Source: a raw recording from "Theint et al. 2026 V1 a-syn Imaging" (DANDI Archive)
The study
The authors inject the primary visual cortex (V1) of Thy1-jRGECO1a mice with either alpha-synuclein pre-formed fibrils, which seed aggregates like those in Lewy body dementias, or a control solution. They image the awake mice through a cranial window over the following months, to ask how cortical alpha-synuclein pathology affects spontaneous and visually evoked neuronal activity.

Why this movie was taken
It is one of many sessions, not chosen for what it shows. Mouse 600, awake and head-fixed in front of a black screen, 3 months after injection; the file does not say whether it received fibrils or control. Two-photon imaging of upper-layer V1. jRGECO1a, a red calcium indicator, brightens in neurons and their processes when they fire; aggregates are not reported. Left: fluorescence at fixed contrast. Right: same field, dF/F above each pixel's 30th percentile, black 0% to white +74%, smoothed; faint flickering grain is photon noise. Pixels are 1.1 µm. 150 frames, 0.4 s apart (four 10 Hz raw frames averaged), 0 to 59.6 s, an excerpt of a 3000-frame recording. Averaged frames are rigidly aligned; motion in depth remains, and bleaching is uncorrected. Brief events are blurred by averaging. The picture may be rotated or mirrored.

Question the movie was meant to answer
Without a visual stimulus, which cells or processes in this field change in brightness, when, how often, and separately or together?

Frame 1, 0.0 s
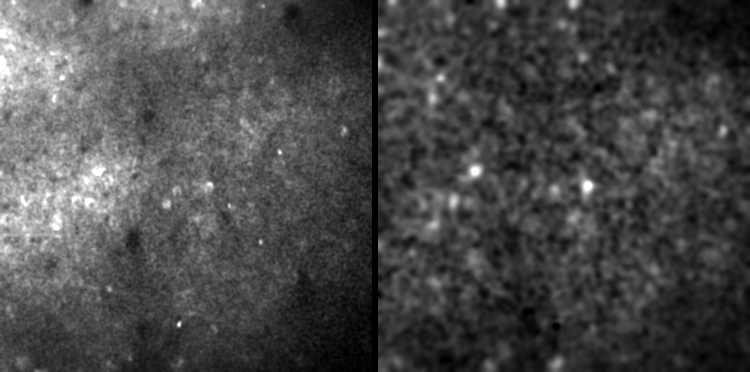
This is a patch of upper-layer V1 about 0.4 mm wide in an awake mouse, where excitatory neurons expressing jRGECO1a sit among the dendrites and axons that form the hazy neuropil. When a neuron spikes, voltage-gated channels admit calcium, the indicator binds it and brightens, and the signal outlasts the spikes as calcium is cleared. V1 stays active without a stimulus, driven by recurrent connections and by arousal and movement, so the recording asks which cells fire spontaneously and whether they fire together. Alpha-synuclein aggregates could alter that pattern, but this mouse's treatment is unknown and one session cannot settle it.

The excerpt opens on an active moment. Two soma-sized spots, probably cell bodies, stand well above their own baselines, with a few weaker ones and several near the field edge, and the neuropil between them is itself raised by roughly 15%. Diffuse calcium of this kind would fit many dendrites and axons sharing input. The onsets precede the excerpt, so this shared brightness does not yet show synchrony. The brightest compact punctum in the raw fluorescence has no raised dF/F, so it is not signalling now; it may be indicator trapped in lysosomes, as known for jRGECO1a, or autofluorescent material. The dark patches are probably blood vessels or their shadows.

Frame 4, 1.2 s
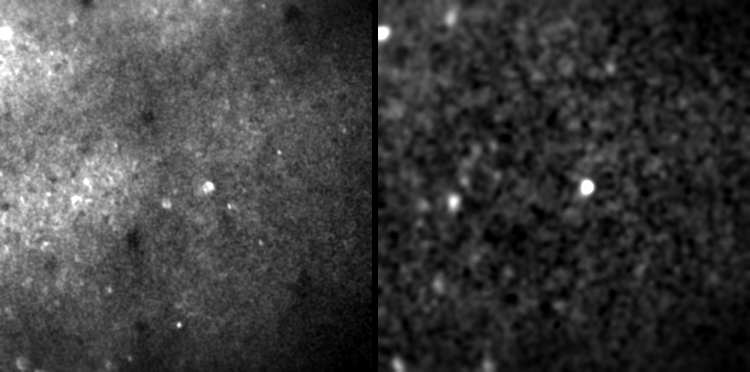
Individual neurons are switching on and off on their own schedules. The central cell body brightens further by 0.4 s and stays high to 1.2 s. In V1 of Thy1-jRGECO1a mice the somatic signal halves within about 0.2 s of the last response (PMC6181368), so this cell is probably still spiking, with calcium entry keeping pace with clearance. The other bright cell from the start is near baseline by 0.4 s, a loss that ordinary clearance can explain, so their shared brightness did not mark a lasting joint state.

Other cells join in sequence. A weakly raised neuron near the faded one becomes bright at 0.4 to 0.8 s and is declining at 1.2 s. A cell near the upper edge follows a similar course, while another at the left edge brightens only at 0.8 s and remains high. Meanwhile the diffuse neuropil signal loses about a third of its height but stays well above baseline, so these cells are taking turns within a broader active period that is slowly subsiding.

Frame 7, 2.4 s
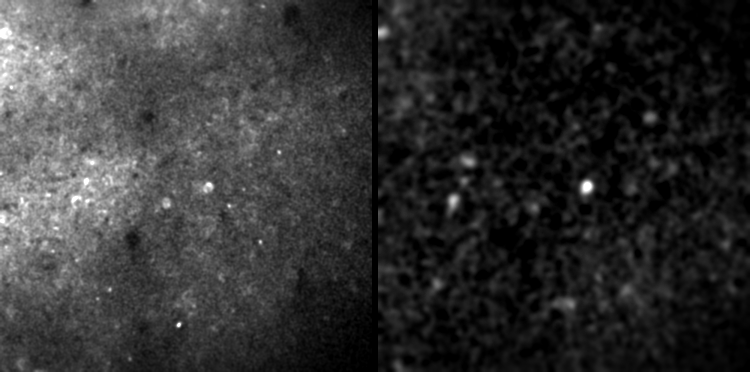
The central neuron is still holding elevated calcium, now for more than two seconds. It stays near the top of the dF/F range to 2.0 s and its bright area shrinks only slightly by 2.4 s. A single short burst should have faded by now, so repeated or sustained spiking probably keeps calcium entering.

Around it, activity keeps changing hands. The neuron that was declining at 1.2 s is weak by 2.0 s, then brightens again at 2.4 s, while a cell just above it becomes clear at 2.0 s and persists. The upper-edge cell fades by 1.6 s, the left-edge cell falls below its peak, and the two lower-edge cells fade by 2.0 s.

Neuropil dF/F falls by about half between 2.0 and 2.4 s, so the broad active period is ending while these few cells carry on. Fixed puncta and cell outlines keep their places as the haze around them thins, so the rebrightening is more likely a second burst than a cell returning to focus.

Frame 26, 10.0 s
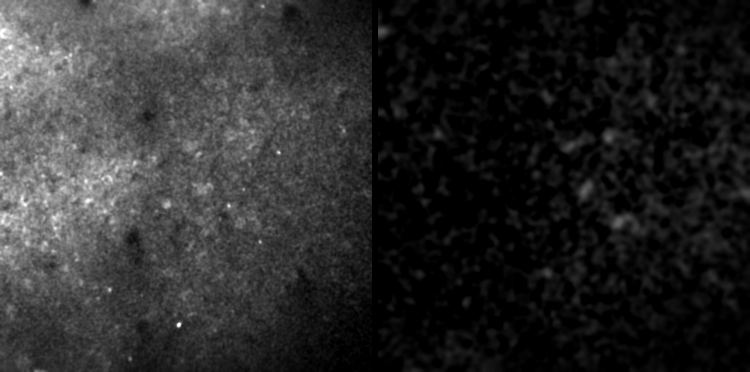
The central neuron comes down from its sustained high-calcium state in steps rather than at once, which fits spiking that thins into repeated smaller bouts. Its dF/F drops by 3.6 s but rebounds at 4.0 to 4.4 s, dips at 4.8 s, climbs strongly again at 5.6 s, and then ebbs with small rises at 8.4 and 9.2 s to a faint signal by 10.0 s. One of the two cells left of it that were active at 2.4 s is still raised at 3.2 s; both are near baseline by 4.0 s. The neuropil, raised since the start, is already at baseline by 2.8 s.

Other neurons take over. A cell just above the central one signals at 4.8 to 5.2 s, at 7.2 s and most strongly at 9.2 s, when the central cell is also up. The clearest grouping comes at 7.6 s: two neighbours near the upper edge and several cells in the lower half are raised together, and neuropil dF/F is higher too. One upper cell was already raised at 6.4 s and the lower right cell at 7.2 s, so only part of the group appears new. This may be a brief, shared rise in network drive. The group is largely gone by 8.4 s, and the field is quiet at 10.0 s.

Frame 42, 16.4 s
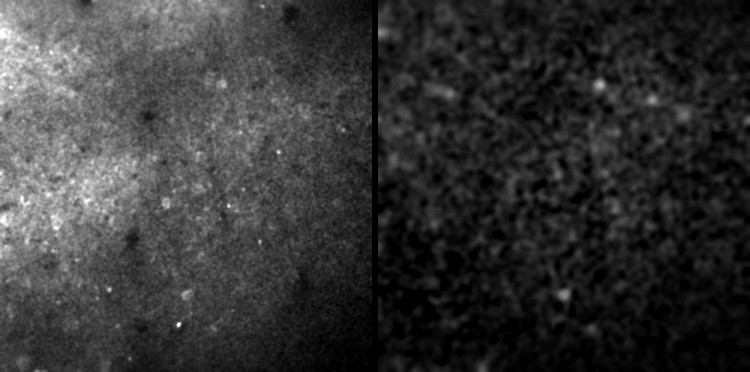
Neurons first fire singly or in small groups, then the network goes quiet before a broader rise in activity. The strongest early event is a pair at 10.4 to 10.8 s, one neuron at far upper left and one above and left of centre, about 120 µm apart, which rise and fade together. At 11.2 s one cell left of centre and another farther down and left are raised. Both have faded by 12.0 s, when a cell below centre and one at the upper edge are bright instead. These brief signals fit short bursts.

Neuropil dF/F then sinks to its lowest level here at 14.0 s, recovers briefly at 14.8 s and is low again at 15.2 s, probably reflecting less shared dendritic and axonal activity. The central neuron is nonetheless weakly raised at 15.2 s, so local firing can persist in a quiet field.

A cell in the lower half fires at 16.0 s. By 16.4 s neuropil rises over much of the field, except parts of its lower half, while several separated cells in the upper half are raised and the lower cell is already declining. This echoes the 7.6 s grouping and may be another shared input, perhaps linked to arousal or movement, although the lower cell started before it.

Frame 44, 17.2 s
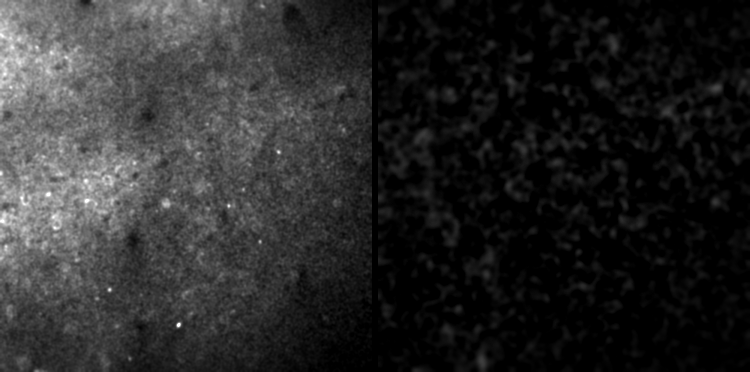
The broader activity at 16.4 s is brief: the network drops back to quiet within 0.8 s, and its cells do not stop together. By 16.8 s neuropil dF/F has fallen and the bright cell in the lower half has nearly vanished, while the brightest upper cell is only partly dimmed. A cell above it and another right of centre stand out only at 16.8 s. By 17.2 s no neuron clearly exceeds the grain. This would fit a short shared drive, probably recruiting cells at slightly different times, followed by calcium clearance.

The speed of the fall is within what the indicator allows. Somatic jRGECO1a signals in Thy1 mice halve within about 0.2 s (PMC6181368), so a cell whose spiking stops can lose most of its brightness between two of these averages. Fixed puncta, cell outlines and dark vessel-like patches keep their places and contrast at 17.2 s, so the quiet is better read as reduced firing than as tissue leaving focus. Whether the 16.4 s rise was one network-wide event or several overlapping bursts stays open, because its cells started and stopped at different times.

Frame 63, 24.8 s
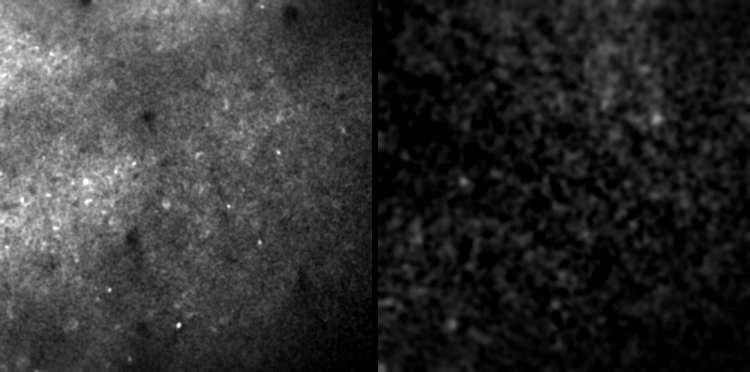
Separated neurons briefly fire as a group, and the network then returns to single turns. At 19.6 s a cell below centre and one at lower right stand out. By 20.0 to 20.4 s a right-hand neuron becomes the brightest cell in the field, its cell body clear in raw fluorescence. The cell below centre, one above centre and one at upper left are raised with it, up to about 240 µm apart, while neuropil rises only modestly. Common input or recurrent connections could recruit such a scattered set. All are low at 20.8 s, yet the right-hand neuron fires strongly again at 21.2 s without the upper cells, so the group does not act as a fixed unit.

A left-edge neuron follows at 22.4 s, then a far upper-left cell and another above and right of centre at 23.6 s, and a bright lower-left cell with the one below centre at 24.0 s. These probably reflect short spike bursts.

By 24.8 s those cells have mostly faded and a diffuse patch of neuropil, roughly 130 µm or more across, is raised in the upper right, with a small bright spot at its lower edge. This could be local input activating dendrites and axons there without strong somatic firing.

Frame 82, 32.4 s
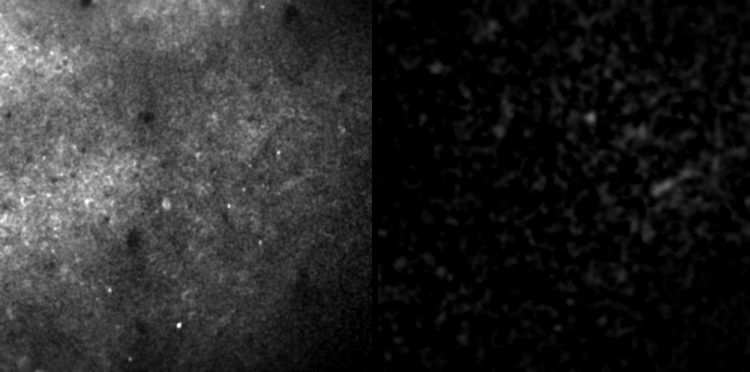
After a lull, a scattered group of neurons fires at about the same time, and it largely repeats an earlier one. The diffuse neuropil patch has gone by 26.0 s. Neuropil rises briefly at 26.8 s and the right-hand neuron fires nearly alone at 28.0 s, but by 28.8 s most of the field is at baseline, with one other cell right of centre standing out. At 30.0 s at least five cell bodies are raised, two of them near the top of the dF/F range. Four of them, the right-hand neuron and those below centre, above centre and at upper left, were also raised together at 20.0 to 20.4 s. Such a repeat suggests common input or mutual connections.

The brightest appear as rings in raw fluorescence, as expected for an indicator carrying a nuclear export signal. Neuropil around the right-hand cells stays dark, so selective spiking explains this group. Most have dropped sharply by 30.8 s; at 31.2 s the right-hand cell stays low while the ones below centre and at upper left rise again, so the members separate.

At 32.4 s a faint streak about 50 µm long crosses the right-hand cell's position and that of a neighbour raised at 31.2 s. It is probably an active dendrite or axon, perhaps belonging to one of them.

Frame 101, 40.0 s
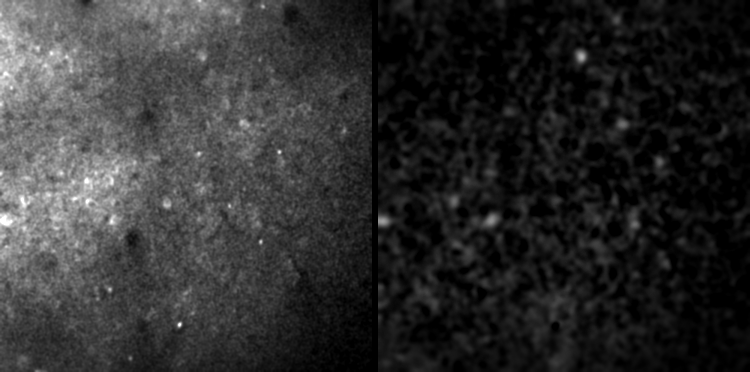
The network fires in short rounds separated by lulls, and its cells join in varying combinations, one of which repeats. At 33.2 s a cell left of and below centre fires strongly. At 33.6 s a ring-shaped far upper-left neuron and another below centre are raised together, while the streak from 32.4 s has gone. By 34.8 s only a faint trace of the upper-left cell remains. That cell is bright again at 37.6 to 38.0 s, now with the neuron above and left of centre, while its 33.6 s partner stays near baseline. These two are the pair that rose together at 10.4 to 10.8 s, so they may share an input, although the upper-left cell also fires without its partner. Both fall sharply by 38.4 s, and a different set is raised at 40.0 s, including one cell near the top and two at left.

Neuropil dF/F broadly rises and falls with these rounds. At 36.0 s it is widespread with only weak somatic signals; at 36.4 s the neuron below centre reaches the top of the dF/F range within it, so shared input may have helped drive that cell. By 36.8 s both have collapsed and the field is almost silent until 37.6 s. Fixed structures barely change, so the drop fits clearance after firing stopped.

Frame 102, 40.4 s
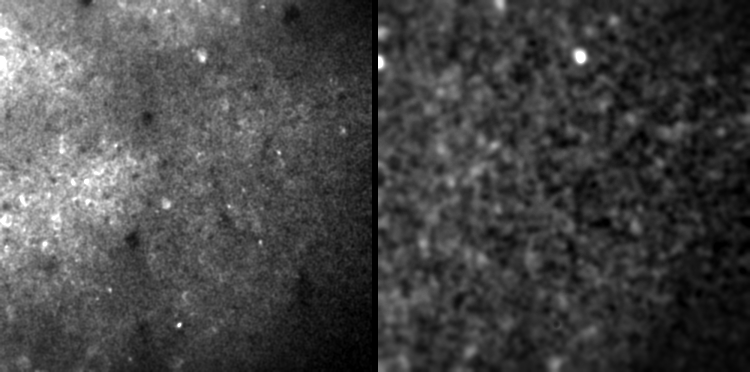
Calcium rises across most of the neuropil within 0.4 s, the kind of change expected when many dendrites and axons receive shared input. Field-wide fluorescence climbs by about 13%, most on the left and least toward the lower right. The neuron near the top, already raised at 40.0 s, climbs to the top of the dF/F range, and its cell body brightens clearly in raw fluorescence, so it is probably still spiking. A second neuron at the upper left edge becomes equally bright, and a weaker one appears at the top edge.

Not all cells join: the two left-hand neurons raised at 40.0 s drop to near the level of the surrounding neuropil, and a cell right of centre fades too. Such losses are within jRGECO1a clearance, which halves somatic signals in about 0.2 s in these mice (PMC6181368). So some neurons stop as the broader drive begins. Bright puncta and cell outlines keep their usual contrast, so motion in depth is unlikely to have produced the rise. Neuropil fluctuations in mouse V1 are known to be coherent over long distances (PMC5519560), which suits a shared input, perhaps linked to arousal or movement.

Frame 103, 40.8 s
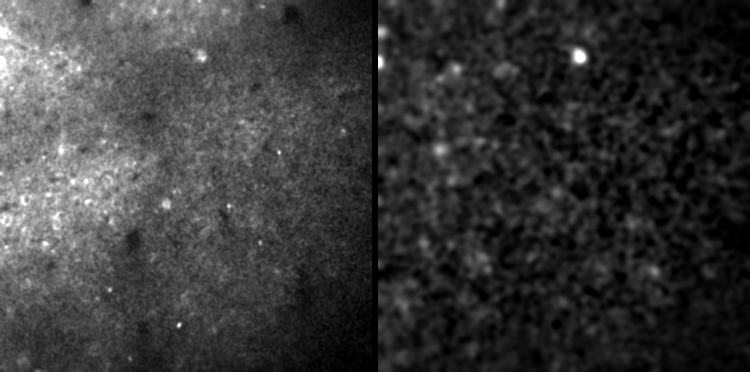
The neuropil's calcium signal loses about half of its sudden rise within 0.4 s, while the most active neurons hold theirs, so somatic activity outlasts the peak of the diffuse rise. Neuropil dF/F is lower across most of the field but still clearly raised. The neuron near the top stays at the top of the range, raised for a third successive frame, which fits continued spiking, since the indicator alone would have faded noticeably by now. The neuron at the upper left edge also remains bright, while the one at the top edge fades. Weaker spots at upper left now stand out, probably partly because the background has dropped.

A sharp peak with a lingering remainder could be a short shared input followed by clearance and some continuing activity. Fixed puncta and cell outlines hold their contrast through the rise and fall, so the change is more likely neuronal than a shift of the focal plane.

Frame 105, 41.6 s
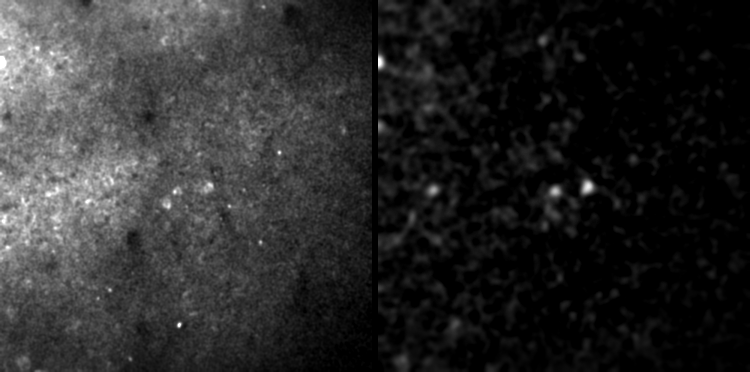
Activity passes from the neuron near the top to two cells near the centre, while the network around them goes quiet. The top cell's signal drops sharply by 41.2 s and is near baseline by 41.6 s, as expected if its spiking stopped and calcium was cleared. The two central cells, roughly 37 µm apart, are near baseline at 40.8 s and bright together at 41.2 s. The right one lies at the position of the central neuron that was strongly active in the opening seconds. A neighbour with bright resting fluorescence rises little more than the neuropil, so selective spiking explains the pair better than motion. By 41.6 s the left member is fading more than the right, and another neuron farther left has joined. Shared local input could recruit such a pair, but one co-activation does not show coupling.

The cell at the upper left edge remains raised. Neuropil dF/F falls steeply at 41.6 s, especially on the right, as expected when shared drive lapses and calcium is cleared, because fixed structures keep their contrast.

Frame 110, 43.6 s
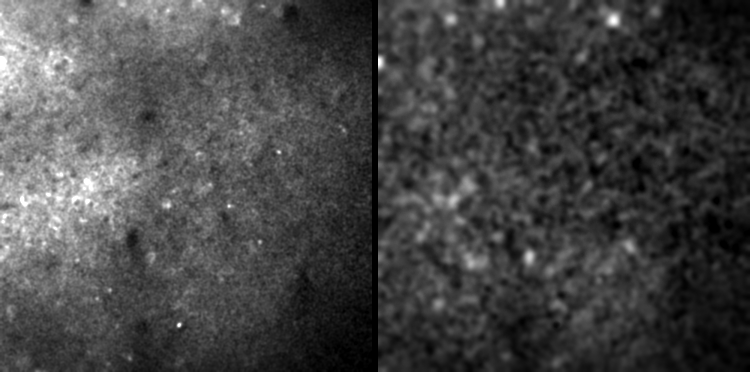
The central pair separates: its two neurons now signal at different times, so their joint activity at 41.2 s did not mark a fixed partnership. By 42.0 s the right member has dropped while the left remains raised to 42.4 s. Then the right one climbs to the top of the dF/F range at 42.8 s as the left falls to baseline. The right cell stays there at 43.2 s, with its cell body bright in raw fluorescence and the neuropil rising only slightly, which fits a strong second burst. A neuron near the top brightens briefly at 42.0 s.

At 43.6 s neuropil dF/F rises over much of the field, especially left and below centre, alongside cells near the top and one in the lower half. This resembles the rise at 40.4 s and may reflect shared input. The right central cell meanwhile loses about three quarters of its signal within 0.4 s. That matches a somatic signal halving every 0.2 s, as reported for these mice (PMC6181368), so it probably just stopped firing as the broader activity began.

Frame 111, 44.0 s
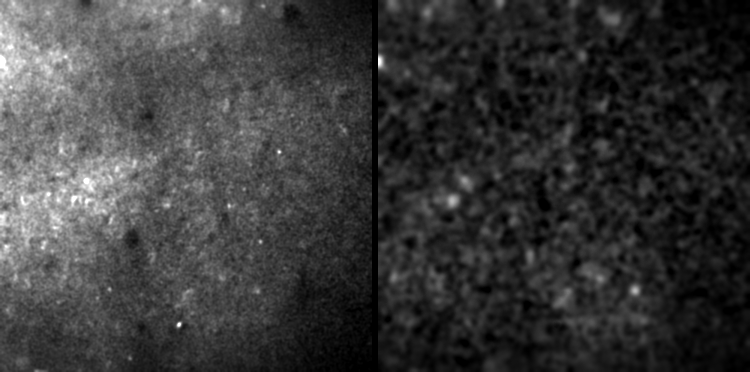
The broad rise at 43.6 s falls back by most of its height within 0.4 s, though the neuropil keeps a modest raised level. Neuropil dF/F falls most on the left, where it had risen most. The cells near the top and the one in the lower half fade with it, while the neuron at the upper left edge stays bright. Two left-hand cells about 25 µm apart, already raised within the diffuse signal, keep much of their brightness, which fits continued spiking in their cell bodies. A different neuron at lower right becomes visible, with fainter patches to its left.

The shared fall could mark the end of the strongest part of a common input, with clearance following. Puncta and cell outlines change little, so this second rise and fall, like that at 40.4 s, is better explained by network activity than by motion, and the lower-right cell has probably begun to fire.

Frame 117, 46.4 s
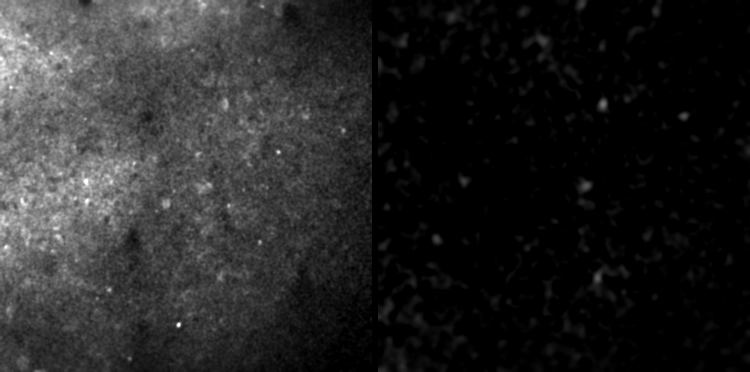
The network stays in a raised, active state, with changing groups of neurons, and then falls silent abruptly. At 44.4 s several separated cells in the upper and left parts of the field are raised together while neuropil changes little. By 44.8 s some have faded and others are only declining, as cells right of centre and toward the upper right stand out. At 45.2 s neuropil peaks again across the field, the third broad rise since 40.4 s. The central neuron, at the same position as the right member of the earlier pair, reaches the top of the dF/F range then and stays there to 46.0 s, its cell body clearly brighter in raw fluorescence. That fits sustained or repeated spiking. The neuron at the upper left edge fades by 46.0 s as one near the top peaks.

At 46.4 s dF/F drops almost everywhere within 0.4 s, leaving weak traces in a few cells. The central neuron loses about 70% of its signal, no faster than after its earlier burst, so the drop fits firing that stopped together and calcium that cleared. Bright puncta, which do not report calcium, persist, and cell outlines stay in place. Fixed contrast is slightly low from 45.6 s, so a small depth shift may add to the fall, but it began before the silence.

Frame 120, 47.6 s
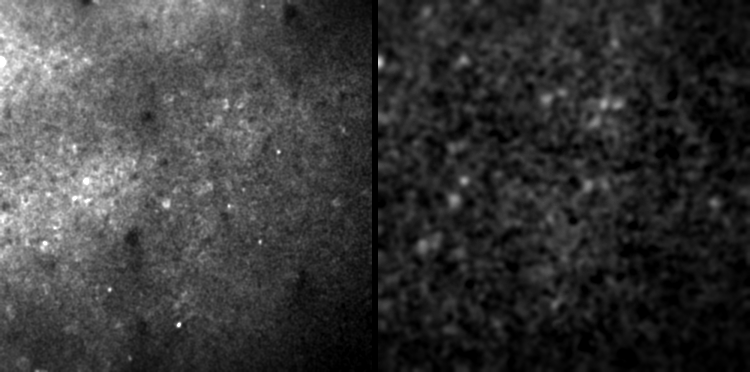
The network emerges from the silence at 46.4 s into a broad, mostly modest calcium rise, with several neurons standing above it. dF/F is almost absent across the field at 46.8 s, begins to recover at 47.2 s, and is raised over much of the neuropil by 47.6 s, less so toward the lower right. Puncta, cell outlines and dark vessel-like patches stay in place throughout, so a brief pause in shared activity followed by renewed drive explains this better than tissue leaving the focal plane. A small depth shift may still have deepened the low point at 46.8 s, when a cell with bright resting fluorescence also dims by about a quarter.

One neuron above and right of centre is weakly visible at 46.4 s, only a trace at 46.8 s, and clear again from 47.2 s. At 47.6 s it is joined by two close neighbours, a pair farther left, several left-hand cells and the neuron at the upper left edge, so the renewed drive probably recruited several cells together. The central neuron returns only weakly, which fits its earlier burst having ended.

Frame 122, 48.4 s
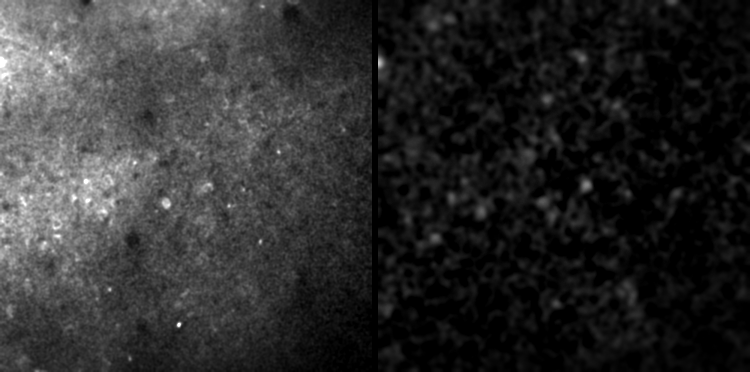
The broad rise at 47.6 s decays over 0.8 s, and its neurons drop out at different times, so they do not behave as one lasting ensemble. At 48.0 s neuropil dF/F falls first and most toward the lower right. Of the close group above and right of centre, two neurons stay raised while the third is lost. In the pair farther left, one member remains bright and the other disappears. A neuron left of centre stands out only at 48.0 s and is fading by 48.4 s, which fits a brief burst followed by clearance.

By 48.4 s the close group has nearly returned to baseline and the neuropil is quieter still. The central neuron, weak at 47.6 s and not distinct at 48.0 s, is now the clearest signal near the centre, suggesting a small new burst, since fixed structures look the same as in the preceding frames. The neuron at the upper left edge remains raised.

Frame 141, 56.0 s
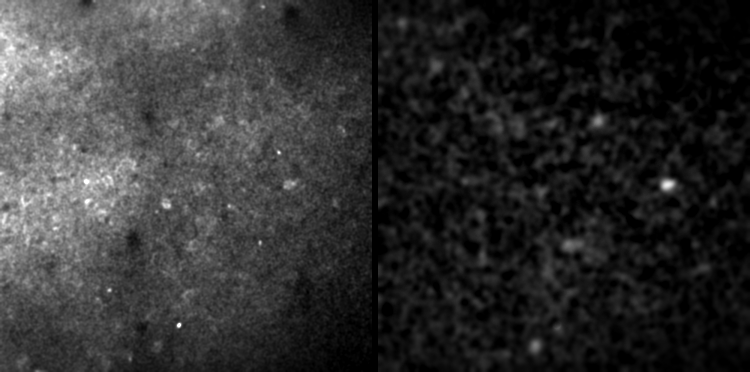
Small sets of neurons keep taking turns, and two earlier combinations reappear. The central neuron's small burst peaks at 48.8 s and is fading by 49.6 s, when the neuron at the upper left edge has ended its long signal and cells at upper left and lower left stand out. At 50.8 s neuropil dF/F is raised almost everywhere, with three widely spaced neurons well above it, which could reflect shared drive. By 52.0 s nearly all of this is gone, as clearance over 1.2 s would allow.

At 52.8 s neuropil rises again with several cells. Among them are the far upper-left neuron and the one above and left of centre, the pair that rose together at 10.8 and 37.6 s. The second of these stays raised to 53.6 s and weakly at 54.8 s, with a fainter neuron in the lower field, while the neuropil is low. By 56.0 s the right-hand neuron is near the top of the dF/F range, its cell body newly bright in raw fluorescence. Neurons above and below centre accompany it more weakly, as they did at 20.0 and 30.0 s, with a modest neuropil rise. A third joint appearance makes common input or mutual connections more likely for these cells, though three events remain few.

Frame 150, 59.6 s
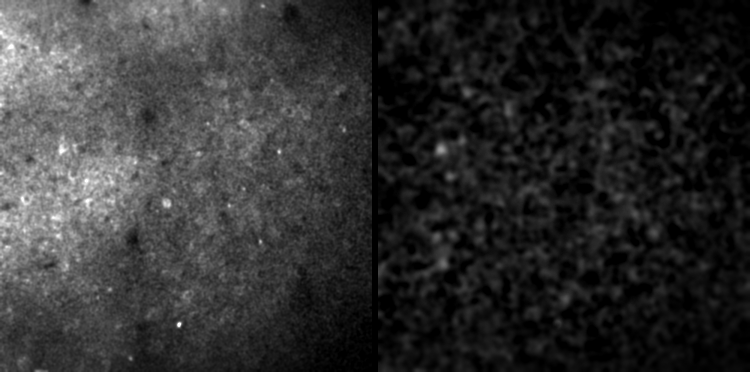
The network ends the minute with brief firing in changing neurons and two quick swings in the neuropil. The right-hand neuron is near baseline by 56.8 s, and the field stays quiet at 57.2 s. A neuron above centre then reaches the top of the dF/F range at 57.6 s, its cell body newly bright in raw fluorescence, while two weaker cells and the nearby neuropil rise modestly. It is still raised at 58.0 s and lost by 58.4 s, which fits a short burst and clearance. Neuropil is by then raised over the upper half, and separate cells at far upper left and below centre stand out.

At 58.8 to 59.2 s dF/F almost vanishes everywhere, then partly returns at 59.6 s. Puncta and cell outlines keep their contrast while the calcium signal is gone, so this is better explained by a pause of several tenths of a second in shared activity than by tissue leaving focus. A left-hand neuron at 59.6 s, clear in both signals, probably fired as activity resumed.

